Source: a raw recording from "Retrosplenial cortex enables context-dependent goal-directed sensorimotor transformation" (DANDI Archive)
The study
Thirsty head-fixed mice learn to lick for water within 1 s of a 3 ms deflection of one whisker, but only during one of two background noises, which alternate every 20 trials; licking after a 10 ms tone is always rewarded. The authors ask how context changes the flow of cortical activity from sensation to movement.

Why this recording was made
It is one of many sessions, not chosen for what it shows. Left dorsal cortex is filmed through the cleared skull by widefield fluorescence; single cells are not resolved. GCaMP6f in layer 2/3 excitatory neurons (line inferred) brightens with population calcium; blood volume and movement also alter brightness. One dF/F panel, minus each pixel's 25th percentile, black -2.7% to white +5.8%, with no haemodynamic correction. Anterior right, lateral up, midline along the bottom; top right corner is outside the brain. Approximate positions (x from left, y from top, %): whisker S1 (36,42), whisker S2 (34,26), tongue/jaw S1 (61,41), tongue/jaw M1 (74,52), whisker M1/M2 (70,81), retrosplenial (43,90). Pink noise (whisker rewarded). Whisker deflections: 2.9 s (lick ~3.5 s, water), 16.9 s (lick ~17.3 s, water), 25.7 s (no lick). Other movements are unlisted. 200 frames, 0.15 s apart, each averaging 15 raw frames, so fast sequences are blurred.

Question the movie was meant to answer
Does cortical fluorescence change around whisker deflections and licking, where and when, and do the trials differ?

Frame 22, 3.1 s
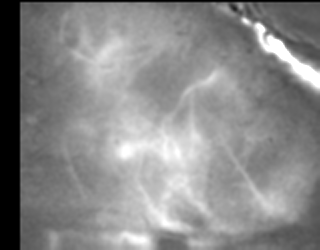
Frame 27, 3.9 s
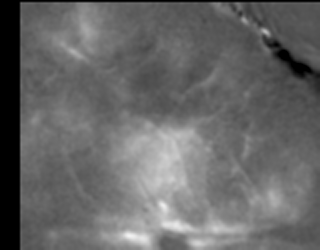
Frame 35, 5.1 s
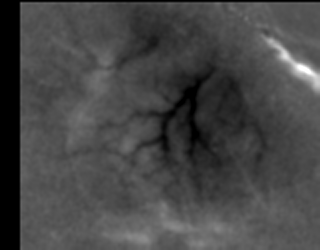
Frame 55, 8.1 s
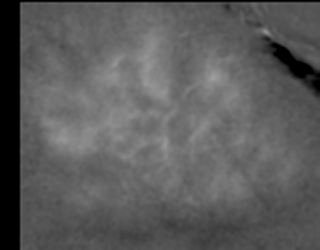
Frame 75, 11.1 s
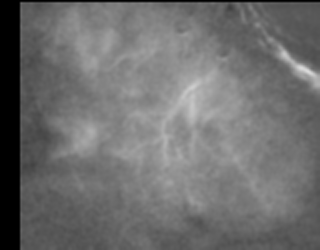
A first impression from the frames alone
Midline and medial vessels flash with one polarity, independently of the rim: possible rapid venous emptying rather than pure brain shift. Seen: in the bursts at 3.1, 11.3, 17.2, 23.9 and 27.2 s the midline always shows the same bright patches beside a dark block. The medial vessels become mostly single bright lines. The rim does not follow them: it is bright at 3.1 and 24.4 s, mixed at 11.3 s, faint at 23.9 s and dark at 17.2 and 27.2 s. The posterior hook is clearest at 3.3, 17.2, 17.9, 27.2 and 28.1 s, mostly with a dark or mixed rim. At 24.6 s vessels across the field instead look embossed with paired bright and dark edges, as translation predicts. The straight frontal vessel also brightens slowly from 13.5 to 17.0 s while the rim stays bright. Inference: at least two processes operate. One is tissue displacement. The other could be rapid passive loss of blood from bridging veins and the sinus region, for example from body straining that changes intracranial or venous pressure. My earlier notes treated both as one brain shift, which may be too simple. Defocus or non-rigid deformation remains a strong rival.

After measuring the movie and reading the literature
Veins near the sinuses brighten around licks
In all five mice filmed, including one without a calcium sensor, large vessels near the midline or back edge of the cortex brightened just before every recorded lick, probably because movement briefly pushes blood out of these veins, although blood volume and pressure were not measured.

Three things were never measured in this recording: blood, intracranial pressure and body straining. Raw frames were also unavailable, so the registration that the first reader proposed could not be done. What follows concerns where and when brightness changes, with the cause inferred.

The midline and several peripheral vessels flash together in the main movie. Midline patches jump by 5-6% (pairwise r 0.98-0.99), the posterolateral vessel and posterior hook follow (r 0.93 and 0.87), and the anterolateral rim does not (r -0.04). The first reader's separation of rim from midline therefore holds. The straight frontal vessel is a poorer example: its profile is partly a displacement pattern here, and frame 170 also carries a strong displacement score.

The flash recurs in all six movies from five mice. A vein chosen in each brightened in 14 of 14 lick trials, by 1.78% on average against 0.47% at random onsets, and had done so by the frame of the recorded lick. None of six no-lick trials did so within 0.9 s; one did within 1.6 s. Flashes are not unique to licks, since 21-51% of random windows contain one. Unlisted movements are a likely reason, but no body video was available.

The single GFP mouse shows the flash at three of three licks, one without a stimulus, so calcium is not needed. In simulation, a shifted dark vessel gives paired edges, and a blurred or jittering one gives a bright centre with dark flanks. A vessel losing blood gives a single bright line. All 14 chosen-vein profiles match the last, though the hook has small dark flanks, and broad scattering changes at the curved margin would escape this test. Frame averaging, clipping and percentile subtraction alter size and zero level, but do not readily produce this shape.

I therefore favour brief emptying of draining veins at movement onset, at about two in three. A stronger change toward the outflow appears in the GFP vein and one vessel of the main mouse, but is weak, irregular or reversed elsewhere, so I do not claim it. Central vessels take part less, not never.

The passages I read of the source paper do not mention this. Its 60 ms retrosplenial effect cannot be tested with 150 ms bins; in the GFP mouse the retrosplenial circle rises 0.9-2.5% some 0.25-0.55 s after one whisker stimulus, a caution for later midline signals.

The biology is mostly known. Eyre et al. reported rapid haemoglobin loss in draining veins at walking onset, and GFP brightening with movement is published. What remains new is the licking setting and the fluorescence appearance.

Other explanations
1. Axial movement, tilt, or a changing fluid layer or skull contact at the curved margins: about 20-25%. For: always tied to movement-like bursts, affects peripheral vessels, hook has small dark flanks. Against: simple in-plane models of defocus predict near-zero net area (0.14) and deep flanks, seen in 0 of 14 chosen-vein lick profiles. Very broad blur or changed light scattering would escape this test.
2. Lateral shift or sub-frame oscillation alone: about 5%. Against: simulation and profiles, antisymmetric control in frame 165, rim plus one translation axis explain R2 0.26-0.34. For: shift is real at 24.6 s, present at frame 170, and shapes the frontal vessel.
3. Active venous or dural constriction, instead of passive collapse: not separable; about 5% as a distinct account.
4. Calcium: not sufficient, because the GFP mouse shows it at 3 of 3 licks, but it adds to the broad medial glow in GCaMP mice.
5. Product of processing: subtraction of each pixel's 25th percentile sets zero and can make an ordinary state look dark between flashes; dF/F division exaggerates dim midline pixels; clipping hides peak size and rim range; 15-frame averaging could turn lick-rate oscillation into symmetric lines, but the jitter simulation predicts dark flanks. Selecting one 30 s excerpt per session limits rates. None of these alone makes one-sided vessel lines timed to licks.

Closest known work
NEAREST: PMC11931294 (Eyre et al. 2025; opened, long passages). Head-fixed mice; large veins draining to the sagittal sinus and meningeal veins lose haemoglobin rapidly at walking onset, with one example of a narrowed vein; pressure compression is proposed, not measured. Same: vessel class, rapid onset with movement. Differs: spectroscopy, walking, aged wild-type and disease mice.
PMC12119086 (opened, passages): GFP brightens about 1% at locomotion onset, attributed largely to haemodynamic occlusion, with occasional vessel-shaped brightening; licking named as a strong driver of brain movement. Differs: mostly two-photon, no sinus-end vein pattern in the passages read.
PMC4181491 (abstract opening seen in search, not opened): most dural vessels constrict during locomotion. PMC4764666 (Gao and Drew 2016) could not be opened; known through PMC11931294. Garborg et al., cited there, not opened.
LEFT AS NEW: the same kind of event around recorded licks, seen as vessel brightening in uncorrected GCaMP and GFP widefield movies.

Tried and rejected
Rim following the midline: no. Translation template: detects frame 165 (score 1.17, spatial r 0.89), scores 0.03-0.31 at flash frames 22, 23, 77, 116, 117, but 1.02 at frame 170. Defocus and jitter simulated: predicted dark flanks absent in 14 of 14 chosen-vein profiles, small ones present in the hook. Lick specificity: rejected, as flashes are common outside listed events (21-51% of random windows). Universal gradient toward the sinus: rejected. Complete sparing of central vessels: rejected as absolute, they rise less or inconsistently. Early retrosplenial contamination: not testable at this frame interval. Vessel choice was by eye from variance maps, one animal per comparison of GFP.

